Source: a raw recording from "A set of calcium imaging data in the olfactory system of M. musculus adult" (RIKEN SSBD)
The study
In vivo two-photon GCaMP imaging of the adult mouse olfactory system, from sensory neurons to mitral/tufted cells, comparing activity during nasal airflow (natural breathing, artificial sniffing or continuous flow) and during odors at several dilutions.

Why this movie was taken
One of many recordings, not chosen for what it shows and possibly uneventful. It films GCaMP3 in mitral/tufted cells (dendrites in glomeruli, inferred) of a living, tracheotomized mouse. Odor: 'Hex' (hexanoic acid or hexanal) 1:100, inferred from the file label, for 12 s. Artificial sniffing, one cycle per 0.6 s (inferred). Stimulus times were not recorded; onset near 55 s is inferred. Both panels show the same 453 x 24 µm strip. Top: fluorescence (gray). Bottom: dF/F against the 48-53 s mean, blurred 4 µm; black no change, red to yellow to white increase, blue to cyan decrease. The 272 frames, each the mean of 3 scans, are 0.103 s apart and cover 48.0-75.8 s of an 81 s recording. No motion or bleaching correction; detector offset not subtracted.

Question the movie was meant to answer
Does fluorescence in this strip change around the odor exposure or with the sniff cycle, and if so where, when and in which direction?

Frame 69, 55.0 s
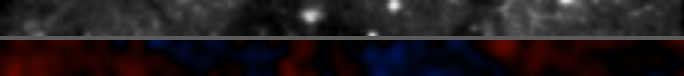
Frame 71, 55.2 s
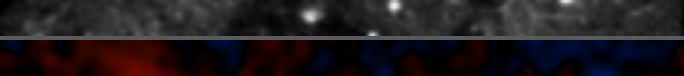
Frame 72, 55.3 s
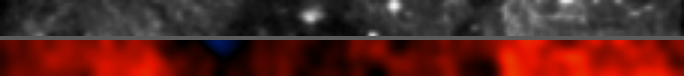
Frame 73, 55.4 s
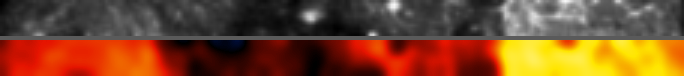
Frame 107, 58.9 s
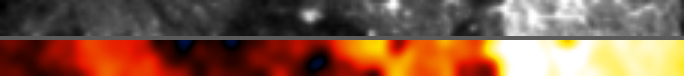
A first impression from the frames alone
Odor delays one glomerulus within the sniff, and the delay outlasts its main response. Seen: the two ends peak together before odor (for example 54.9 s). During odor the bordered glomerulus lags by about 0.2 s (62.3 against 62.05 s). After odor they run nearly opposite (71.9, 72.5 and 72.7 s), although mean calcium is returning to rest. Extending the 0.60 s rhythm from 54.9 s predicts peaks near 62.1 and 72.3 s. The far outer neuropil roughly keeps to these, while the bordered glomerulus comes later, so it is probably the one that shifts; a small error in the period would weaken this extrapolation. My notes record the same shift in four trials. Inference: GCaMP3 saturation or slow clearance could delay peaks at high calcium, but hardly once pulses are back near pre-odor size. Residual odor, a lasting change in local inhibition, or a switch from tufted-dominated to mitral-dominated output could explain it. In other work these two cell types lock to different sniff phases.

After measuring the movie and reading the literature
Odor shifts one bulb area's sniff timing, outlasting odor
In one imaged strip of a mouse smell centre, a strongly odor-driven area that pulses in step with the far end before odor runs about a third of a sniff late during odor and almost opposite afterwards, for the 5-8 seconds that could still be filmed, in four of four trials; why it lasts is untested.

First, what could not be tested: there was no blank trial, airflow trace or odorant trace, and every movie shows one field and one odor. The cause of the shift is therefore open.

Before odor, the bordered area and the far outer neuropil pulse together with each 0.6 s sniff: their lag is within 0.04 s in four of four trials. During odor the bordered area runs 0.195-0.208 s late in four of four. After odor it runs 0.26-0.30 s late, nearly half a sniff, and 0.23-0.27 s late in the last 3.5 s. The outer neuropil keeps its own timing to about 0.04 s, so the bordered area is the one that moves. It extends to the image edge and may hold more than one glomerulus; an area on the left shifts slightly earlier.

The shift is not made by processing. An artificial in-phase pulse added to the same post-odor trend is recovered in phase, and the rhythm exceeds every other period tested. Registration leaves it unchanged, and clipping is absent after odor. Averaging three scans affects all areas alike. Simulated saturation and slow clearance add at most 0.013 s.

Some results weaken the story. Trial 10 is faint at the end, and its lag may be shrinking (0.193 s). The mid region keeps phase during odor but lags 0.12-0.13 s just after odor in two of four trials, so a brief delay may not be special to the bordered area.

The plainest explanation is late excitation from lingering odor or a slow sensory after-response. Post-odor pulses rise faster than they fall and fade over 3-8 s. In the nearest paper I opened, small post-odor transients are put down to incomplete clearance. Against this, in two of four trials the mean ends 10-15% below its pre-odor level while pulses remain late. Either the early airflow pulse is suppressed or it is outweighed; the excerpt ends too soon to say. Later trials begin in phase, so the change is temporary. A tufted-to-mitral switch is possible, but in one study excitatory odors advance mitral spikes.

The probable source, Iwata 2017, was not readable; its title makes a phase shift during odor expected. No passage I opened reports the reversal outlasting odor, but the two most relevant papers were closed, so I claim no novelty. The observation is solid for this strip. A timing afterimage held in the bulb has about a one in five chance. An odorant trace, longer recordings and sensory-axon imaging would decide.

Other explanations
1) Bulb-internal after-effect (lasting inhibition delaying or removing the early pulse with little odor left), about 25%. For: low mean with late pulses in 2 of 4 trials; L's lasting lead. Against: waveform resembles excitation, not dips. Test needed, not possible here: odorant trace or sensory-axon imaging.
2) Tufted-to-mitral change of the dominant signal, about 10%, may coexist. For: anesthetized putative mitral cells fire later than tufted at rest (269 against 150 ms). Against: excitatory odors advance mitral spikes there, to 207 ms. Cells are not separable here.
3) GCaMP saturation or slow clearance as main cause, <3%. In 27 simulated settings the extra lag was at most 0.013 s, against 0.20-0.30 s measured; a simplified model. Mid, also rising to more than twice baseline, keeps phase during odor. Pulse shape in G is distorted during odor (slope ratio 0.71-0.90), so kinetics may colour that value.
4) Sniff-generator change, <2%: outer keeps phase.
5) Motion, clipping, detrending, <2%.

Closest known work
Nearest opened: PMC6597857, artificial inhalation with M/T imaging. Same: wide, cell-dependent latencies after inhalation, and small post-odor transients, attributed to incomplete clearance. Different: 0.25 Hz inhalation; no lasting phase reversal in the passages read. Left as possibly new: a near-antiphase rhythm for 5-8 s after odor.
PMC7378796 (opened): baseline sniff-locking differs in mitral and tufted cells and odors shift mitral phase, but forward. PMC8059884 (opened): glomerulus-specific glutamate latencies and some prolonged post-odor increases. PMC4672005 (opened): dilution and adaptation delay responses by median 3-24 ms. PMC5719977 (opened): long backgrounds, not sniff phase. PMC10957668 (opened): review, mitral and tufted phases.
Not opened: Iwata 2017 (probable source); Patterson 2013 PNAS, PMC3761593 (not open), whose title reports an odor afterimage.

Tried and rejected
Period error; motion (a first attempt, a check, failed on a software argument); clipping; detrending (injected pulse); indicator kinetics (bound in a check, simulation); sniff-locked dips as sole cause (waveform). Not separable: a constant early pulse plus a decaying opposite pulse, against true loss of the early pulse; in trials 9 and 10 amplitude nears zero by 75 s and the excerpt ends. Projection, averaging, excerpting: frames average three scans (0.103 s, about six per sniff), which blurs all areas of a frame alike and cannot delay one against another by 0.26 s (inference); the top panel was used, not the blurred dF/F; the excerpt stops at 75.8 of 81 s, so the end of the shift is not seen.

